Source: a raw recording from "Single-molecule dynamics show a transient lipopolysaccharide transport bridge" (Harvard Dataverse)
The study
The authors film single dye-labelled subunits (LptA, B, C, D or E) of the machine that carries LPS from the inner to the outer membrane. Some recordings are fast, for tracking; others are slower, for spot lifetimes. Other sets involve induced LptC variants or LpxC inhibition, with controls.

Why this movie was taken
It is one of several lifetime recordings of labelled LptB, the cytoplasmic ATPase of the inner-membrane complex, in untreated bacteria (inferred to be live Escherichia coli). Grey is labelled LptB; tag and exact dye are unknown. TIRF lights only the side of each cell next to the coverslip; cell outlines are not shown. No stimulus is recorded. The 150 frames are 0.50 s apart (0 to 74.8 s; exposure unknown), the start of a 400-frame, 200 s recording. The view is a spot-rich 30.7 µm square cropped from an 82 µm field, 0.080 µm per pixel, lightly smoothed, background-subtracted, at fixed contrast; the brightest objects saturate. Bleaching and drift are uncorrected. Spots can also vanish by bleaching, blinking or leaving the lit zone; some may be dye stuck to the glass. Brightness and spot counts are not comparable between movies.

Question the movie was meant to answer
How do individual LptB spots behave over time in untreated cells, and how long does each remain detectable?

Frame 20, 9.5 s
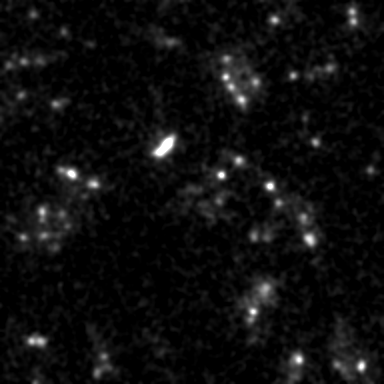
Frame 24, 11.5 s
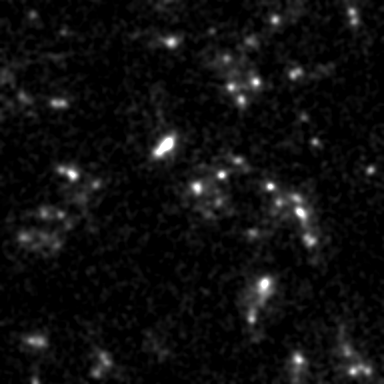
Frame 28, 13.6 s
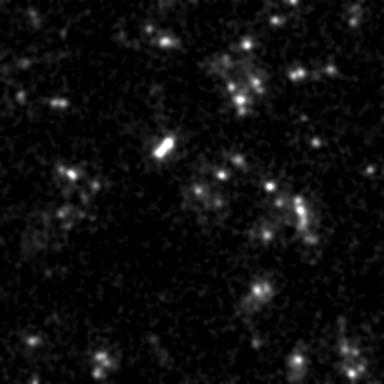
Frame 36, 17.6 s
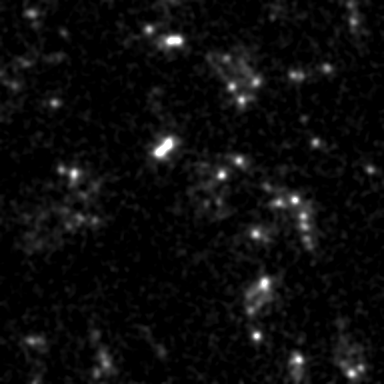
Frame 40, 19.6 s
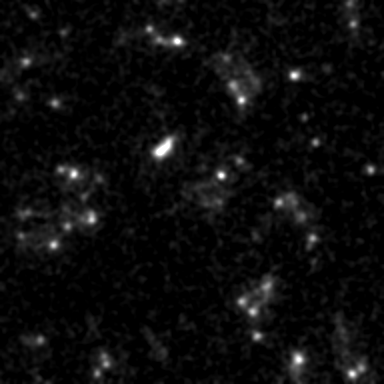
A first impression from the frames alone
A dim site appears occupied for most of the movie beneath brighter turnover. Seen: a dim spot recurs at the same position in most sampled panels from 8.5 to 42.7 s, again at 51.2 to 59.7 s, and at 65.8 and 70.3 to 74.8 s. Brighter LptB nearby masks it at times. The notes mention a dim hold here only in the last interval. With other dim fixed spots (the oblique strand and the isolated right-hand spots), this suggests a faint but very long-lived class. Inference: bright spots may be multi-dye or overlapping LptB that exchanges fast, while single tethered complexes are dim and persistent. A detection threshold would then bias lifetimes toward short values. Structured background or dye on glass under the cells is an alternative.

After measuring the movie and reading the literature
One long-lasting LptB spot, not a dim class
One faint-looking labelled LptB spot stays in place for at least 70 seconds, but its brightness is ordinary, and in four movies dim fixed spots last no longer than bright ones (54 of 174 against 48 of 170 last 20 seconds or more).

Three needed tests could not be run: unlabelled cells, a matched bleaching control, and the rest of the recording. The source paper was not readable.

LptB is the ATPase at the inner-membrane end of the machine that carries LPS to the outer membrane. The first reader saw a dim LptB spot recurring at one place and proposed a hidden class: dim, single, tethered complexes that last long beneath bright multi-dye spots that exchange fast.

The one spot is real. At (218, 202) px it switches on near frame 10 (about 4.5 s), while a brighter neighbour is still lit, and is present in 140 of 140 later frames, about 70 s, to the end of the excerpt. The apparent gaps come from brighter neighbours. It is about as still as spots away from cells (robust scatter 28-50 nm), although its plain scatter is 60-71 nm and its fitted level drifts upward. Single frames show it, so averaging did not create it.

It is not unusually dim. Its amplitude of 57 compares with a median of 61 for long-lived in-cell sites in this movie. Of three other examples offered, two are brighter (81 and 95), and the third (45) lies outside the cells.

The proposed class predicts that dim fixed spots outlast bright ones. In four LptB movies, 54 of 174 dimmer and 48 of 170 brighter in-cell fixed tracks lasted 20 s or more (difference 0.03, interval -0.07 to 0.13). The test finds a simulated inverse trend in 20% of tracks nearly always, but one in 10% only about half the time. A small class, or one below detection, therefore remains possible. The faintest testable tracks (amplitude 18-24) lasted that long in only 1 of 46 cases. One LptC movie shows the predicted trend weakly, but it is lost at a higher threshold.

The threshold concern is right in general: persistent injected spots of amplitude 30 break up as the threshold rises, but spots as bright as this one largely survive.

Stuck dye cannot be excluded here. In the LptB movies long-lived sites concentrate under cells (for example 61 of 63 in haze, main movie), so glass dye explains few; in one LptC movie only 23 of 37 do.

The best reading is one immobile LptB spot of ordinary brightness from a broad dwell distribution. Its dye number, tethering and cause of persistence are untested. Short and long dwell populations are familiar from other proteins (PMC5482060), and these recordings were taken to measure lifetimes. The spot stands; the dim class is not supported.

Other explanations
1. A separate dim, persistent class beneath bright, fast multi-dye spots: less than 5% as a sizeable class. Against: no brightness dependence, and the site is not in the dim tail. In-cell tracks of amplitude 14-18 and 18-24 last at least 40 frames in 0 of 36 and 1 of 46 cases, although injected persistent spots of amplitude 20 do so in 0.88 of haze sites at the same threshold. Not excluded: a class under about 10% of tracks, or fainter than about 18.
2. Dye stuck to glass or to the cell exterior: about 15%. For: it is as still as off-cell spots. Against: the glass density, 0.0061 per square micron, predicts about 2 sites over the cell area, against 64 found (46 after merging). Sticking to cells remains possible, and without unlabelled cells this cannot be tested.
3. Structured haze or background: less than 3%. It would not switch on at frame 10, and blank haze gave 0.00 of 40 long runs.
4. Several molecules visiting one site in turn: about 5%. No off interval at 0.5 s, but fast replacement is not excluded.
5. Threshold bias: a real effect, but not a cause of this site. Injected 126-frame spots of amplitude 30 give runs of 106, 49 and 6 frames at thresholds 15, 25 and 40; amplitude 57 gives 126, 126 and 110. Donor noise was scaled with amplitude, so this is optimistic for dim spots.

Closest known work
- PMC5482060 (steroid receptor single-molecule tracking): nearest paper opened; passages read. Same: single-molecule dwell times in living cells need two exponentials, and estimates depend on acquisition settings and bleaching. Differs: mammalian chromatin, not LptB; its bias concerns sampling time and bleaching rather than a dim class. Left as new: only this one LptB instance and the lack of brightness dependence here.
- PMC10842706 (source): could not be opened. Same system and measurement by the record; content unchecked.
- PMC11458178 (LptB2FGC dynamics): passages read. Cites the source; abstract describes ESR and mass spectrometry, not live-cell dwell.
- PMC13742822 (LptB2FGC-LptH structure, preprint): opened, 1786 characters, no match for dwell terms.
- PMC8727689 (Lpt complex stability): opening of abstract only.

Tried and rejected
Rejected readings:
- Intermittent reoccupation: per-frame fit never below 46 in frames 11-150.
- Presence from frame 1: onset near frame 10.
Measurements against, or not helping, my reading:
- LptC 02Aug: dimmer fixed tracks last longer, rho -0.26, p 0.001 at T=15. In cells only: -0.23, p 0.036 at T=10; -0.17, p 0.10 at T=15; +0.10, p 0.46 at T=25. That movie has 17 of 40 long sites off cells, and only 23 of 37 lie in haze, so sticking to glass is not rare everywhere.
- All-track brightness against dwell in LptB is weakly positive (rho 0.07-0.28), confounded by noise detections and mobile spots.
- At T=25 the quartile fractions are 0.31, 0.16, 0.22, 0.31: uneven, without a trend.
- Merging close sites reduces the main movie from 63 to 48 long sites, so the densities of a check are inflated under crowded cells.
- The gapped LptC movie does not serve as a bleaching control: different protein and date.
Missing tests: unlabelled cells, bare-glass recordings, a matched bleaching control, independent cell outlines (my mask comes from LptB haze), and the remaining 250 frames. Track breaks shorten dwells.

